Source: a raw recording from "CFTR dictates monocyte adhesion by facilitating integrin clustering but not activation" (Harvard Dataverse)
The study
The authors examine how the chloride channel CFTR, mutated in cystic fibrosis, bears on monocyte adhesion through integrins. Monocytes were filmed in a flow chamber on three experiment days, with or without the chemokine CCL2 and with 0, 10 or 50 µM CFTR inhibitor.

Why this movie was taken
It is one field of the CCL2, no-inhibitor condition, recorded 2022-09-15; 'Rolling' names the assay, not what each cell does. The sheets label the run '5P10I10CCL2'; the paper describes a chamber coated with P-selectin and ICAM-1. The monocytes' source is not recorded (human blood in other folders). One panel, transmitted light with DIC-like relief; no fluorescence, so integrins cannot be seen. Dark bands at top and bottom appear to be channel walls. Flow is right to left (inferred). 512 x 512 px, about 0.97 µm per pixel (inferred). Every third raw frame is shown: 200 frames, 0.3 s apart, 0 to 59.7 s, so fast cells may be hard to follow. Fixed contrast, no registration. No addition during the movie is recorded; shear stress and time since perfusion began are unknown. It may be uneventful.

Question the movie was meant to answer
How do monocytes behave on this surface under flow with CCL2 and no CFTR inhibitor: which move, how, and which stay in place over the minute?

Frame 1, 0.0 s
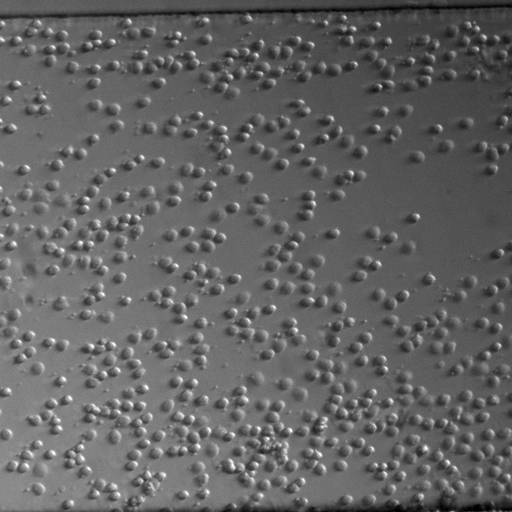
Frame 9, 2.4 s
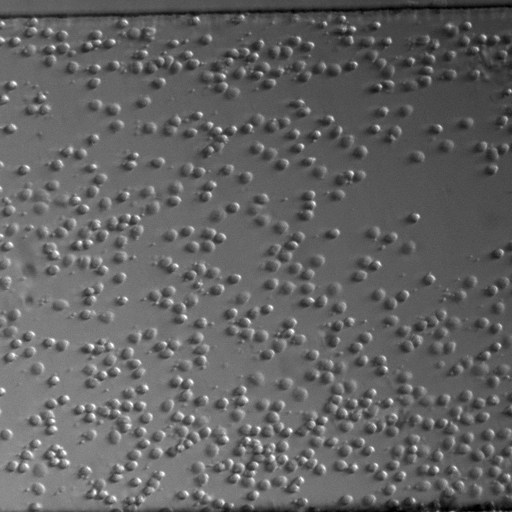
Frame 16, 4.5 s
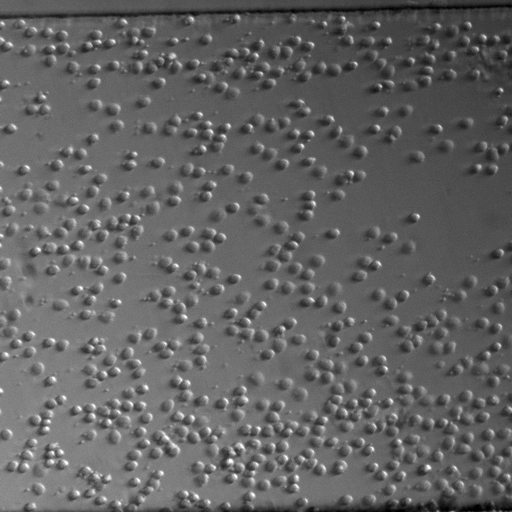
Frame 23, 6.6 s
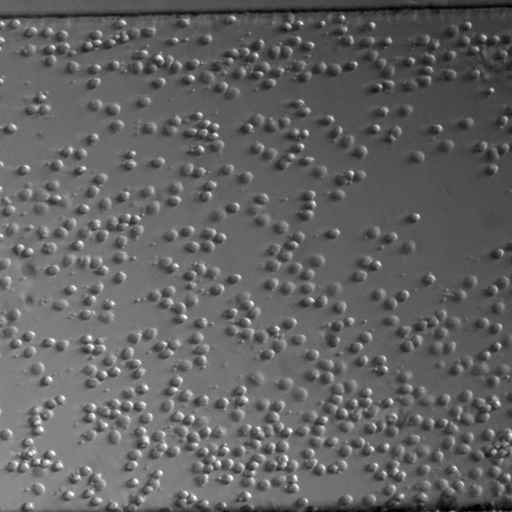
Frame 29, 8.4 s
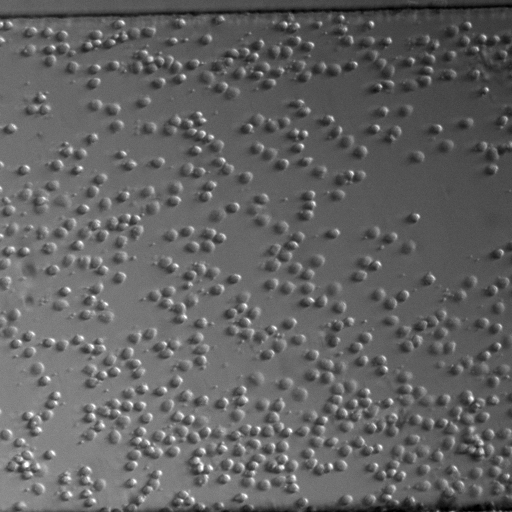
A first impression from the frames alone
Held cells are nearly all present from the first frame; clear rolling-to-arrest conversions are hard to find. Most cells seen at 0.0 s keep their places to 59.7 s. The rollers followed in the notes mostly pause, slip and leave. If surface CCL2 readily converted rolling into arrest, some rollers should visibly stop and stay within a minute. Their scarcity suggests that arrest mostly happened earlier, perhaps during settling or slower flow, that the remaining movers are unresponsive, or that good sites are taken. This matters for the CFTR comparison, because the fraction held would then report the history of loading more than conversion during filming.

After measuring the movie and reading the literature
Stuck monocytes had already stopped before filming began
In a one-minute film of white blood cells flowing over an adhesive, chemokine-bearing surface, about 450 cells are stuck from the start, almost none leave and at most three rolling cells are seen to join them, so the number stuck mostly records what happened before the camera started.

What cannot be tested comes first: the start of perfusion was not filmed and its time is unknown, so the cause and moment of arrest are inferred.

Monocytes recruited from flow roll on P-selectin; a chemokine such as CCL2 lets integrins grip ICAM-1 and the cell stops. If that were common during this minute, rollers should join the held cells. Almost none do. Of 501 sites held in the first 20 s, 499 are still held by the same cell at the end; one leaves. Cell-like sites between the walls go from 449 to 451. Three candidates arrive, one or two convincingly; looser or stricter scoring gives three to five. The method recovered 59 of 60 simulated arrivals. It sees arrivals over about 37.5 s, so the rate is 4.8 per minute, at most 14. Movers are present throughout, about 73 objects per frame at roughly 3 um/s.

The other CCL2 field agrees (173 to 176, four arrivals). Three steady no-CCL2 fields hold only 15-25 cells. This movie's arrivals per mover-minute are, if anything, higher than without CCL2 (p=0.08), and pooled CCL2 movies are not distinguishable from them (7 vs 14 events, p=0.47). So nothing is shown about CCL2's effect on conversion; five comparison fields from one day with unmatched density cannot show it.

Did the held cells stop under different conditions? Most look flatter and wider than rollers, in every third of the field and from the start, consistent with spreading; but 53 of 173 look like rollers. One no-CCL2 film shows resting cells leaving, 74 of 81, as motion speeds up, so some films include a slower phase. Against this, simple accumulation at today's rate would need about 94 minutes, or 32 at the upper limit, which is possible. Taken sites are unlikely: held cells cover about 27% of the field. Unresponsive rollers remain possible and unseen.

Could data handling produce the result? Every third raw frame was shown, unregistered. A 20 s hold spans 67 frames and there is no drift, so skipping cannot hide lasting arrests, though it can hide brief stops and fast cells; the median images favour stationary cells, which is why the erased-cell control was needed. It is one plane with no projection, and crowding can conceal an arrest on top of a held cell.

The source paper could not be opened. The nearest opened result is sub-second CCL2-triggered adhesion (PMC3656870). What remains is a caution: the adherent fraction here chiefly reports history before filming.

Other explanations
1. Remaining rollers are non-responders or survivors of a responsive pool (about 0.5, compatible with the above): speeds match no-CCL2 rollers (2.5-3.3 vs 2.8-3.4 um/s). Receptor state not visible. Against: this movie's arrivals per mover-min are higher than without CCL2 (0.082 vs 0.024; 3 vs 14 events, p=0.08), though both CCL2 movies pooled are not (7 vs 14 events, rate ratio 1.4, p=0.47). Too few events to show equality.
2. Steady slow accumulation at the present rate (about 0.3): needs about 94 min, or 32 min at the upper limit. Not excluded without the perfusion time.
3. Good sites taken (about 0.1): held cells cover about 27% of the field; field 1 with 173 held cells has a low arrest rate too (4 events). Patchy coating could hide it.
4. Balanced exchange: excluded, 499 of 501 sites keep their cell.
5. Detection artefact: unlikely, 59 of 60 control and stable over thresholds 0.55-0.65.
6. A different sticky cell type, independent of CCL2 (about 0.1): the 7-30-fold smaller held set without CCL2 argues against, but loading density was not matched.

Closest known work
Nearest opened: PMC3656870 (passages): immobilised CCL2 (MCP-1) raises THP-1 adhesion to VCAM-1 within 100 ms of contact. Same chemokine, rapid response; AFM and VCAM-1, not rolling on P-selectin/ICAM-1. 
PMC13685610 (opened): follow-up citing the source paper; CCL2-driven rolling-to-adhesion as the model; no arrest kinetics under flow in the parts read.
PMC3983478 (opened, no match). Abstract only: PMC3392659, chemokine cues after capture giving arrest; PMC9692129, P-selectin alone activates neutrophil beta2 integrins over minutes.
Left as new: only the count, that in these films the held set almost entirely predates recording.

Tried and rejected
Nearest-neighbour dwell episodes gave 119 'arrived and stayed'; rollers passing over dim held cells break detection, and correlation scoring gave 3. Raw no-CCL2 held counts include dirt and walls, so cell-like sites were counted. A first morphology comparison was contaminated by dirt. A claim that CCL2 and no-CCL2 rollers arrest equally often was dropped: too few events. The per-minute rate was corrected for the 37.5 s exposure. NA field 1 arrivals were not used as a rate; several are existing cells shifting. Relief of held cells without CCL2 was closer to rollers, but with 5-10 cells per movie it is not used. One script failed and was rerun.

